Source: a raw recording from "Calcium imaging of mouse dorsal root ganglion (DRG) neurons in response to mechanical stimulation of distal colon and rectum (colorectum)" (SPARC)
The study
The authors record DRG neurons ex vivo, still connected to the distal colon and rectum (colorectum), to characterise how colorectal afferents respond to mechanical and chemical stimuli and which ganglia hold them.

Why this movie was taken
It is one of many recordings across ganglia (T12 to S1), mice and stimuli, not picked for what it shows. It films the L1 ganglion of mouse 20200609 (female, 19.7 weeks, zymosan group; the record does not explain the treatment). VGLUT2 sensory neurons express the calcium sensor GCaMP6f (brighter when calcium rises). From the file name, the stimulus is probably graded distension (15 to 60 mmHg); onset times are not recorded. Top: widefield fluorescence, reduced in size. Bottom: the same field, aligned, showing each spot's rise over baseline relative to its surroundings (black none, white 4%), lightly smoothed. It hides changes shared by the whole field; movement, focus shifts or debris can light it up, and rings or crescents are probably dust. One frame in 12 was kept (175 of 2100, about 35 s, roughly 0.2 s apart), so brief events can be missed. Scale unknown. Few of a ganglion's neurons serve the colon.

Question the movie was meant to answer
Do any L1 neurons change calcium during colorectal distension, and if so, where and when?

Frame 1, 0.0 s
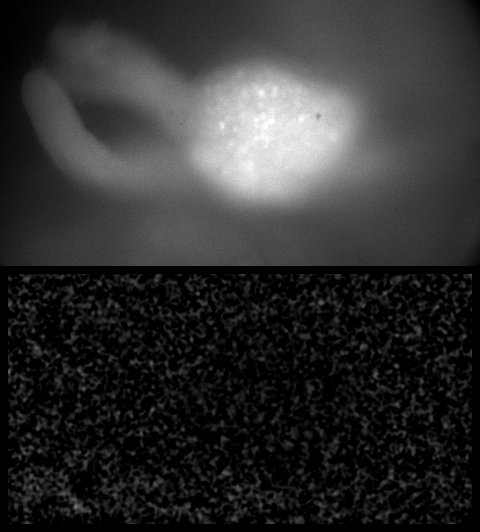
The L1 ganglion holds the cell bodies of sensory neurons, each sending one branch to the periphery and one to the spinal cord. The tightly packed somata glow as a rounded mass with two cord-like bundles on one side, probably a root and nerve or two branches, and fainter tissue on the other. Colorectal afferents reach thoracolumbar ganglia such as L1 mainly through the splanchnic nerves. Stretching the gut wall should open mechanically gated channels in their endings; spikes then travel to the ganglion and can invade the soma, where voltage-gated channels admit calcium and GCaMP6f brightens. Graded distension would thus test which of these few cells respond, and at what pressure if its timing were known.

The ganglion now appears to be at rest. Some somata stand out brightly in the raw fluorescence, but that reflects sensor expression, resting calcium or depth, and does not show firing. In the change map no soma-sized spot rises over the ganglion; the grain is weakest there and strongest over dim tissue, as expected of photon noise, and the brightest patch lies outside it. Whether distension has begun is unknown, and activity already steady in a cell could be absorbed into its baseline.

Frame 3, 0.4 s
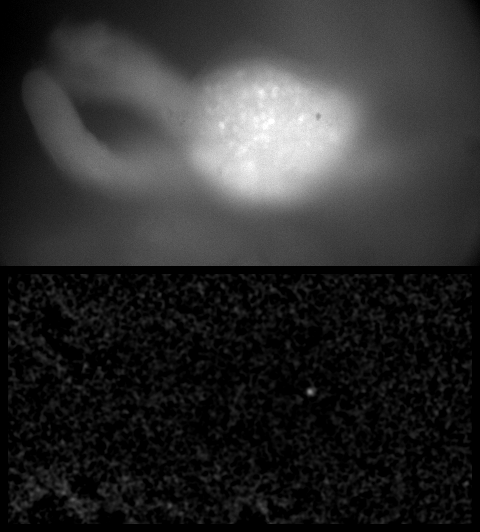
One sensory neuron on the side of the ganglion away from the two bundles is probably taking in calcium. A compact, soma-sized spot, not distinct from the grain at 0.0 s, appears over the ganglion by 0.2 s and strengthens at 0.4 s to about 2% over baseline, while its neighbours stay flat. So quick a rise suits spikes invading the soma and opening voltage-gated calcium channels, since GCaMP6f typically responds within tens to a few hundred milliseconds. The cell is caught at the very start, so its firing may have begun as the recording did or slightly before. Out-of-focus light from the packed ganglion dilutes a single cell's signal, so the true rise is probably larger.

Persistence in place argues against photon noise. A dark speck lies more than a soma's width away, but neither it nor the ganglion moves measurably here, so brighter tissue being uncovered is an unlikely cause; a GCaMP-like decay would strengthen the case for calcium. One active cell would fit the sparse colorectal innervation, yet without a distension onset it could equally be spontaneous or serve another target.

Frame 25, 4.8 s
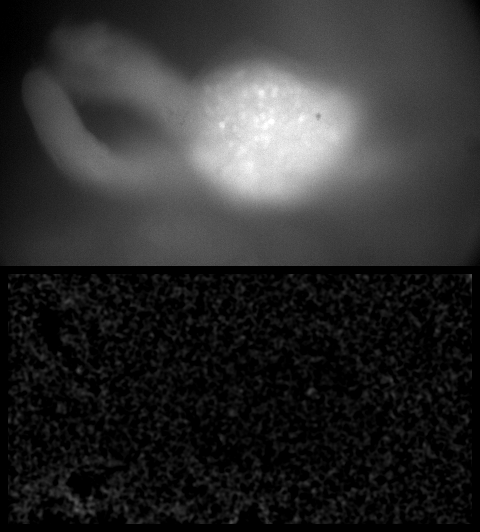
The single active neuron at the ganglion end away from the bundles has taken in calcium in at least two bouts and is now clearing it. Its signal levels off near 2% between 0.4 and 1.2 s, climbs to a peak of nearly 4% at about 2.0 s, shows a shoulder near 2.8 s, then falls gradually from about 3.4 s, leaving roughly a quarter of the peak on the change map at 4.8 s. A second rise on top of the first suggests renewed spiking, with calcium adding to what remained; the final fall, with a time constant near 1.2 s, suits the end of firing as pumps and mitochondria clear the cell.

The ganglion and the nearby speck hold their position to within about 2% of a soma's width throughout, and the spot stays compact and fixed, so movement does not explain it. No other soma joins in, and the patchy change over the bundles and dim tissue looks like noise or drift. A rapidly adapting distension afferent could behave this way, but so could a spontaneously bursting cell; the stillness of the preparation gives no sign that the gut was being stretched.

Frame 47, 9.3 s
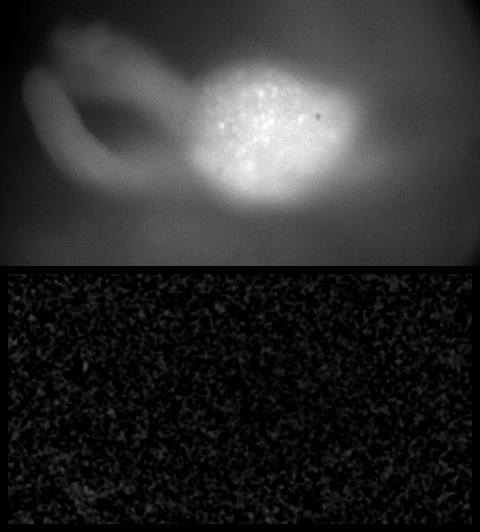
The L1 neuron that was active earlier finishes clearing its calcium, and then the whole ganglion shifts slightly, probably because something has begun to pull on it. The cell's last trace fades into the grain at about 6 s and does not come back through 9.3 s, so it has probably stopped firing, although a single spike or short burst could be too small to detect.

At about 6.4 s the ganglion steps sideways by a few percent of a soma's width and stays displaced through 9.3 s, while a sliver at the inner edge of a bundle flickers. That edge holds axons, not somata, so nerve movement explains it better than neuronal calcium. A similar held shift begins at nearly the same time in a second distension recording of this ganglion, and the published preparation holds each pressure for 5 s (PMC6513768). This could therefore be the first distension step tugging the nerve, though no pressure is recorded.

If so, the neuron fired and fell silent before the gut was stretched, which favours spontaneous firing over a distension response. No other soma visibly takes in calcium during the shift.

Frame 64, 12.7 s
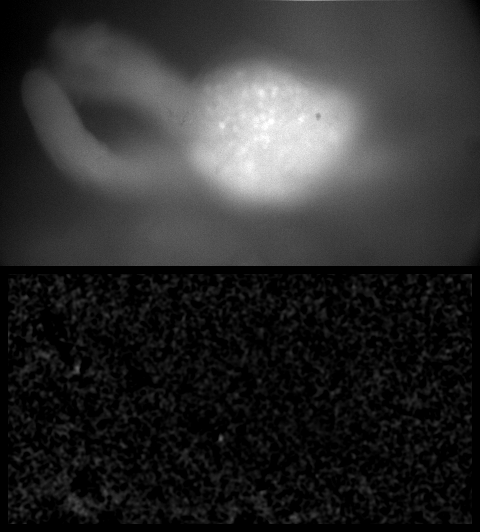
The L1 neuron that was active earlier stays quiet, no soma shows a convincing calcium rise, and the ganglion now springs back from its held shift. It stays displaced until about 11.1 s, then returns abruptly by 11.3 s, some 4.7 s after it first moved. A pull that starts and stops sharply fits a timed stretch of the gut better than slow drift, although the cause is not recorded.

The sliver at the inner edge of a bundle returns at 9.9 s, vanishes by 10.5 s and is back at 12.7 s. A tiny second spot, over the bundle-side part of the ganglion, appears with it at 9.9 and 12.7 s and is absent or lost in the grain between. Taken alone, that spot could pass for a cell firing briefly. But it shares its timing with a bundle edge that contains no somata, and both brighten when the nerve slides relative to the ganglion, so movement explains both. The earlier neuron's rise was different: it lasted several seconds while the ganglion stood still and did not follow the bundle edge.

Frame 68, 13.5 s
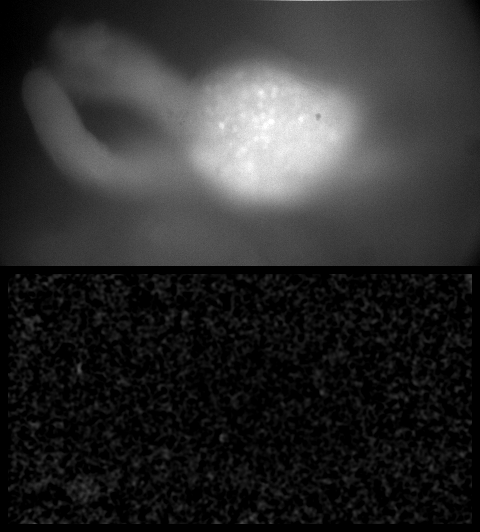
No L1 soma shows a convincing new calcium rise; instead, the nerve jerks briefly and a fresh displacement of the tissue seems to begin. The sliver at the bundle edge and the small spot over the bundle-side part of the ganglion strengthen together at 12.9 s, as the bundle slides relative to the ganglion, then fade together through 13.5 s. A fall over about half a second would also suit GCaMP6f decay, but the bundle edge holds axons, not somata, and follows the same course.

As these fade, the dim tissue beyond the outer bundle starts to brighten, from about 13.1 s. That tissue has no packed somata, so a renewed pull or change of depth is likelier than firing. Whether it will be held like the shift that began at 6.4 s is not yet clear.

A faint spot just visible beside the dark speck at 13.5 s lies more than a soma's width from the previously active neuron, so it is not simply that cell firing again. It barely exceeds the grain, and the speck's own edge may account for it.

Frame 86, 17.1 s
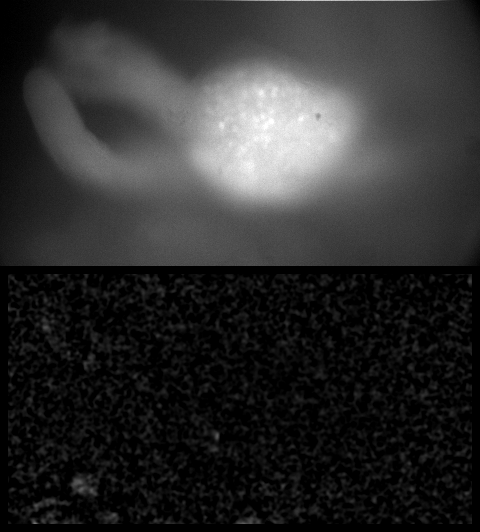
The tissue around the ganglion is held in a second displaced position, and no L1 soma shows a sustained calcium rise during it. The patch beyond the outer bundle, which began to brighten at about 13.1 s, stays raised through 17.1 s, joined by curved bands. A level kept for several seconds where no somata are packed suits tissue held under a steady pull better than drifting dust or neuronal firing. It brightens more than it did during the shift from 6.4 to 11.1 s, as a stronger stretch of the gut would explain, though pressure is not recorded.

The faint spot near the speck at 13.5 s does not persist or grow, so noise or the speck's edge is the likelier source. At 17.1 s a small spot appears at the bundle-side margin of the ganglion. It could be calcium entering a cell there, but it is brief and lies where earlier spots followed the sliding of the nerve. Any afferent with a low pressure threshold in this focal plane should have responded if this is distension; none visibly does, although weak or brief signals could be missed.

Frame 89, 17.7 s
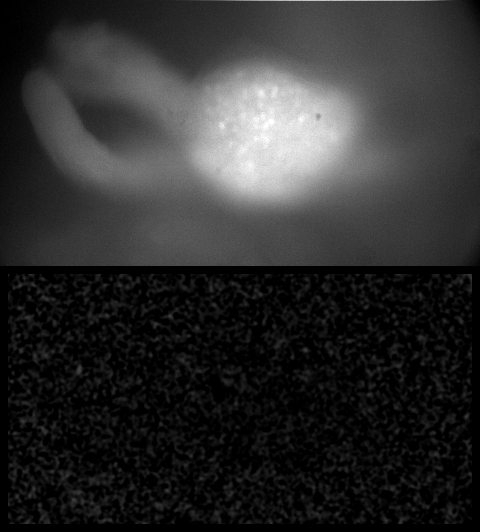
The second pull on the preparation is released here, with no L1 neuron showing a convincing calcium response. The patch and curved bands outside the ganglion weaken from 17.5 s and are almost gone by 17.7 s, and the ganglion itself jumps back over the same moments, about 4.4 s after the patch first brightened. A joint, abrupt return fits a held stretch being let go, whereas neurons clearing calcium would fade independently and more slowly.

The spot at the bundle-side margin of the ganglion persists at 17.3 s but is lost in the grain by 17.5 s. Soma calcium usually takes longer to clear after a burst, though a weak signal could sink into the noise this quickly, so movement is again the better explanation. The bundle-edge signal strengthens at 17.3 s and disappears, and a small spot shows farther out by 17.7 s, as expected of a nerve sliding back.

Two holds of similar length, separated by a short rest, resemble timed distension steps more than irregular gut contraction, but this remains an inference. The earlier active neuron stays quiet.

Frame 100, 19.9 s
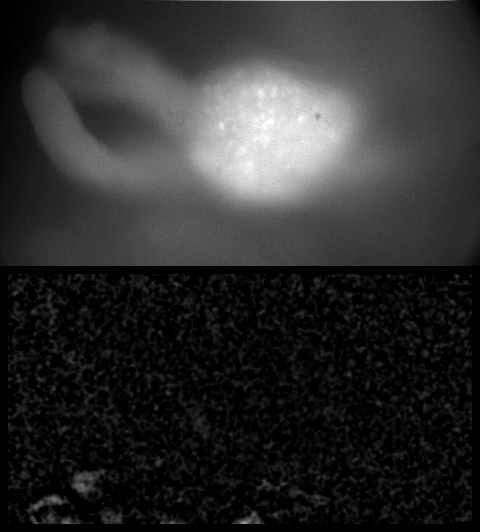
A third and stronger pull takes hold, and still no L1 soma shows a convincing calcium rise up to 19.9 s. Between 19.3 and 19.5 s the ganglion jumps sideways by about 8% of a soma's width, and the patch beyond the outer bundle, dark again at 18.5 s, brightens in the same moments to about twice its level in the previous hold, with curved bands and further patches along the same side. Because the packed ganglion moves as the patches appear, displacement of the whole preparation explains them better than firing in tissue that holds few somata. Onsets at about 6.4, 13.1 and 19.4 s are roughly evenly spaced and grow in strength, as stepped distension would predict, though pressure is not recorded.

The bundle-edge sliver appears at 18.1 s, vanishes, returns at 19.5 s and is gone again at 19.9 s while the patches remain. The nerve therefore slides on its own schedule as well, perhaps because it is tethered differently.

A faint streak at the ganglion's bundle-side margin at 19.9 s is too diffuse to call a cell. The earlier active neuron stays quiet, so no second response is established.

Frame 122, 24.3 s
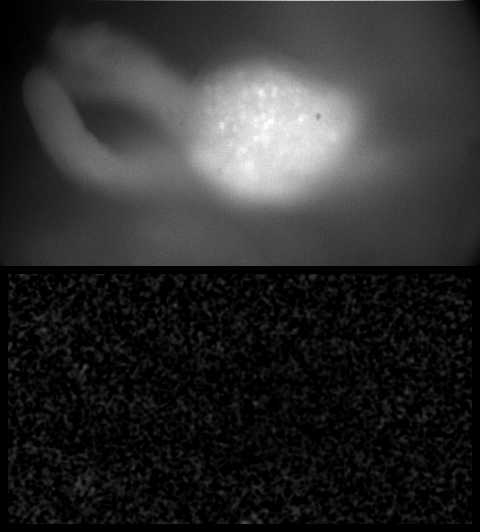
The third displacement is held for about 4.8 s and then released, without a sustained calcium rise in any L1 soma. The outside patches keep their shape from 19.9 to 23.9 s while brightening slowly by about a third, then collapse between 24.1 and 24.3 s as the ganglion jumps back toward its resting place. A slow creep under a steady pull followed by a joint, abrupt return suits stretched tissue better than neurons clearing calcium independently.

This rhythm, three holds of similar length with growing strength, also appears in a second distension recording of the ganglion, while neither of two shear recordings from it shows such a series. Hydrostatic steps of 5 s, used in this kind of preparation (PMC6513768), are therefore the likeliest cause, pulling on the ganglion through its attached nerves.

A diffuse band along the bundles, clearest at 22.9 s, is broad and faint, so nerve movement is likelier than axonal calcium. A small spot at the ganglion's bundle-side margin at 23.5 s is gone by 24.3 s and lies where spots have followed nerve sliding. The earlier active neuron stays quiet through the whole hold, which weakens a link between its firing and stretch.

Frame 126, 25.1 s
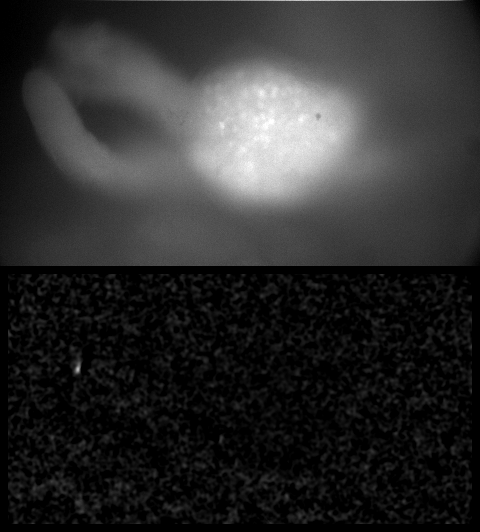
No L1 soma shows a convincing new calcium rise, and the outer nerve bundle is probably shifting slightly again. The sliver on its inner edge reappears at 24.5 s, weakens through 24.9 s, then brightens sharply by 25.1 s. That edge holds axons rather than packed somata, and axonal calcium should follow the fibres along the nerve instead of brightening one short stretch of its border. Movement of the bright bundle edge over the darker gap explains this better.

A tiny spot over the bundle-side part of the ganglion is faint at 24.5 and 24.7 s, lost at 24.9 s and visible again, slightly displaced, at 25.1 s. It again roughly follows the sliver, and fine dark marks near the junction of nerve and ganglion look crisper at 25.1 s, so a shift or focus change remains likelier than a firing cell.

The patches outside the ganglion stay weak, so this displacement seems mostly local to the nerve. The earlier active neuron remains quiet.

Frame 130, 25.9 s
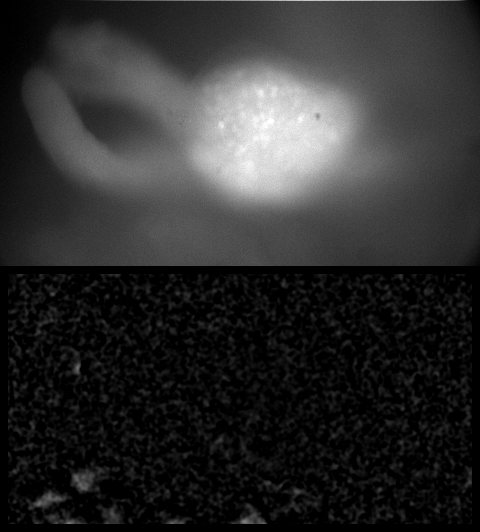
A fourth pull on the preparation begins, and no L1 soma yet shows a convincing calcium rise. Between 25.7 and 25.9 s several separate, irregular patches light up together outside the ganglion, in the places held from 19.4 to 24.1 s, while the ganglion itself jumps sideways by about 8% of a soma's width. An abrupt joint onset where no somata are packed, with the ganglion moving at the same moment, fits displacement rather than neurons firing together.

Onsets near 6.4, 13.1, 19.4 and 25.9 s are spaced by roughly 6 to 7 s, and the last two are clearly stronger than the first. Four such holds would match a series of 15, 30, 45 and 60 mmHg, so this is probably the start of the highest step; gut contraction or perfusion would be less regular, but no pressure trace confirms it.

The bundle-edge sliver persists throughout, though weaker by 25.9 s. The tiny spot over the bundle-side ganglion peaks at 25.7 s and is only a faint smear 0.2 s later, too brief for typical soma calcium clearance, so nerve sliding remains likelier. The earlier active neuron stays quiet.

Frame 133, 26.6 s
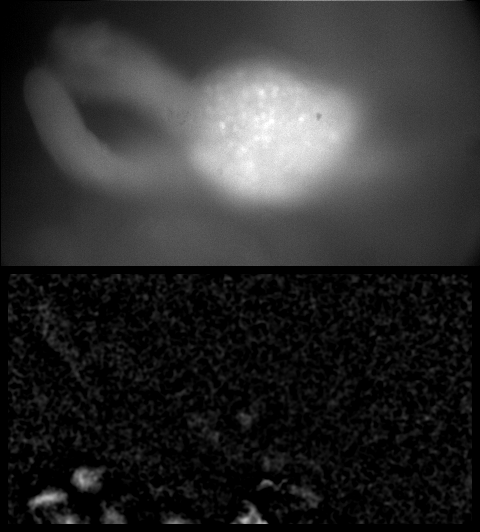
A second L1 neuron probably begins to take in calcium as the strongest displacement sets in. A faint spot within the ganglion, broader and softer than the earlier cell and so probably deeper, appears at 26.1 s and persists to 26.6 s at about 1% over baseline, away from the earlier active neuron, which stays quiet. Its onset falls within a few tenths of a second of the pull that began at 25.8 s, as a high-threshold distension afferent's would, but movement or a coincidental burst could also produce that timing.

The patches outside the ganglion strengthen sharply by 26.1 s, then hold, and a diffuse glow appears at the bundle-side margin with them. The bundle-edge sliver gives way to a faint band along the inner side of the outer bundle. The recording was already aligned before deposit, so some sudden jumps of the ganglion here are frame corrections rather than trembling of the tissue.

Unlike the patches and the glow, the spot showed nothing during the strong hold from 19.4 to 24.1 s. A neuron is also seen firing at this place in two other recordings of the ganglion, one with no measurable steps of movement, which favours calcium. If the spot outlasts the displacement, the case becomes stronger.

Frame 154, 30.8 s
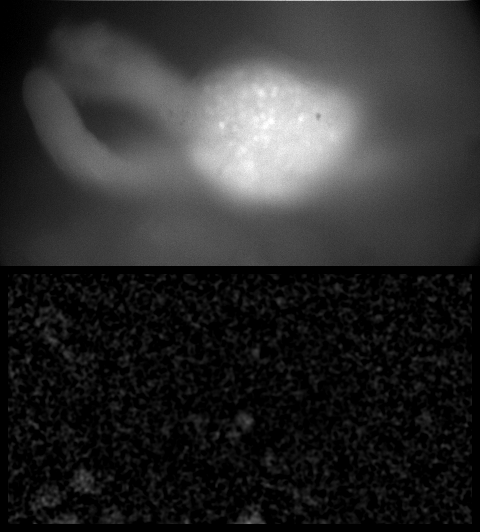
The second L1 neuron has now held raised calcium for over four seconds and is probably truly active. Its signal in the ganglion climbs to about 1.4% near 28 s, fluctuates, and has eased to about half of that by 30.8 s. Meanwhile the outside patches hold strong until about 30.4 s and mostly collapse by 30.8 s as the ganglion jumps back, ending a fourth hold of about 4.8 s. The diffuse glow at the bundle-side margin, which rose with the patches, fades with them; the spot does not.

GCaMP6f usually falls within seconds once spiking stops, so a plateau this long implies repeated firing, with calcium entry roughly matching clearance. Rising at the strongest pull and lasting through it would suit a slowly adapting, high-threshold distension afferent, if the hold is the 60 mmHg step. Against this, a neuron at the same place in a second distension recording fires before any step and not during the last one, so a spontaneous burst that happened to coincide is equally possible.

A fainter patch beside the spot grows from about 29.5 s, toward the bundles, perhaps an adjacent neuron joining in. The earlier active neuron stays quiet.

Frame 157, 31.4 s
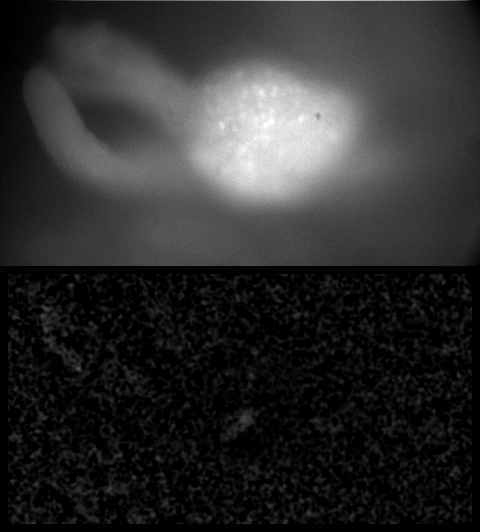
The second L1 neuron is slowly losing calcium while a neighbour beside it gains some, so the signal lengthens into an oblique streak. The first spot persists through 31.4 s at about half its peak. From 31.2 s the streak extends toward the bundles as a separate centre about two small-soma widths away keeps rising, a rise that began near 29.5 s. Two patches in contact but with opposite time courses are better explained by two active cells than by one cell changing shape. In a second distension recording of this ganglion the same two places also light up at different times, the nearer to the bundles well after its neighbour.

A groove or fibre coming into focus could still contribute, since the ganglion has just sprung back and settles over these moments. But the outside patches fade to almost nothing by 31.4 s while both spots remain, so they do not depend on the held displacement. The band on the outer bundle persists and lines up along its length; axonal calcium could follow fibres this way, but a bundle left slightly displaced is likelier. The earlier active neuron stays quiet.

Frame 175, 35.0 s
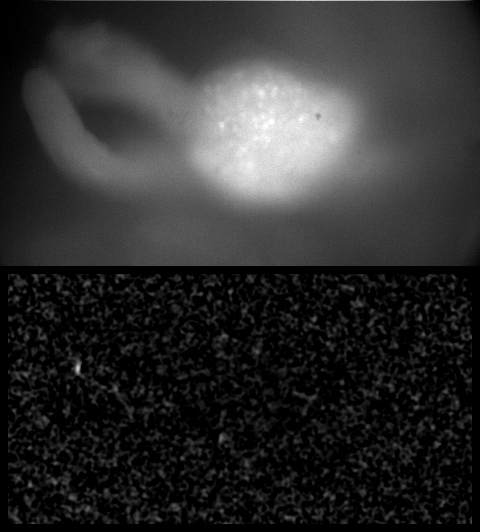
Two neighbouring L1 neurons clear their calcium here, and a third site flashes briefly. The first spot declines gradually and its neighbour peaks near 32.0 s, then both sink toward the grain by about 34.5 s, over several seconds and with no abrupt step. That course suits cells whose firing tails off, and it continues after the ganglion was released at about 30.7 s, so their activity outlasts the pull by three seconds or more.

A further soma-sized spot rises from about 31.4 s at the ganglion end away from the bundles, peaks near 32.2 s at roughly 1% over baseline and is gone by 32.8 s. It lies several soma widths from the dark speck and from the neuron that fired near the start, so it is a different cell. A neuron at the same place fires strongly in two other recordings of this ganglion, which makes a brief burst more likely than an artefact; it comes after the fourth hold, not during it.

By 35.0 s the bundle-edge sliver returns with the small spot at the bundle-side ganglion, the pairing already attributed to nerve sliding. Grain is stronger in this last frame, so weak calcium could be hidden. The earlier neuron stays quiet.

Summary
DRG neurons carry signals from the periphery to the spinal cord. Stretch of the colorectum should open mechanically gated channels in afferent endings, and the spikes can invade the soma, where calcium entry brightens GCaMP6f. Most of the L1 ganglion stayed quiet. One neuron at the end away from the nerve bundles fired near the start: its calcium rose from the first frames, peaked near 4% at 2.0 s and decayed with a time constant of about 1.2 s, gone by about 6 s while the ganglion stood still. A second, probably deeper neuron held about 1% from 26.1 s and waned by about 34.5 s; a neighbour beside it rose from about 29.5 s to 32.0 s. A further cell flashed from 31.4 to 32.6 s.

The preparation was displaced in four holds of 4 to 5 s, at about 6.4, 13.1, 19.4 and 25.9 s, with patches outside the ganglion growing overall from the first to the last. These probably mark the 15, 30, 45 and 60 mmHg steps, each usually 5 s in this preparation (PMC6513768). The bundle edge and a small spot on the bundle-side ganglion flickered together as the nerve slid, so that spot is not a convincing neuron.

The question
Yes, a few L1 neurons change calcium, but none can be shown to respond to distension. The early neuron, away from the bundles, fired and cleared before the first hold, so it was probably spontaneous. No soma responded convincingly in the first three holds. The second neuron began within a few tenths of a second of the fourth, strongest hold and outlasted it by about three seconds, so it is the only candidate distension response. However, a neuron at its place also fires before any step in a second distension recording, and during a shear recording without such steps, so coincidence is possible. Its neighbour began late in the hold and the last cell after it. The step times are inferred from movement, not from a pressure record, and brief, weak or out-of-focus responses may have been missed.

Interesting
1. The movement may be a hidden stimulus record. Four evenly spaced, growing holds recur at similar times in another distension film of this ganglion and not in its two shear films. I am fairly confident that they mark the steps, less so of the pressures. Logging valve commands with each frame would test this.

2. The same places fire in several recordings regardless of stimulus, which suggests that some L1 neurons here are spontaneously active. Spontaneous activity of DRG neurons is described in an inflammatory pain model (PMC11017743), and this mouse is in the zymosan group, but one animal cannot link the two. Recording without stimulation in saline and zymosan mice, then blocking the nerve with lidocaine, would show where the spikes begin. Confidence in the recurring sites is fairly high, in the cause low.

3. The second neuron's slow plateau during the strongest hold could be a high-threshold afferent or a chance burst. Confidence is low. Repeating the 60 mmHg step alone many times at the same focus would separate them, because a true response should return each time.

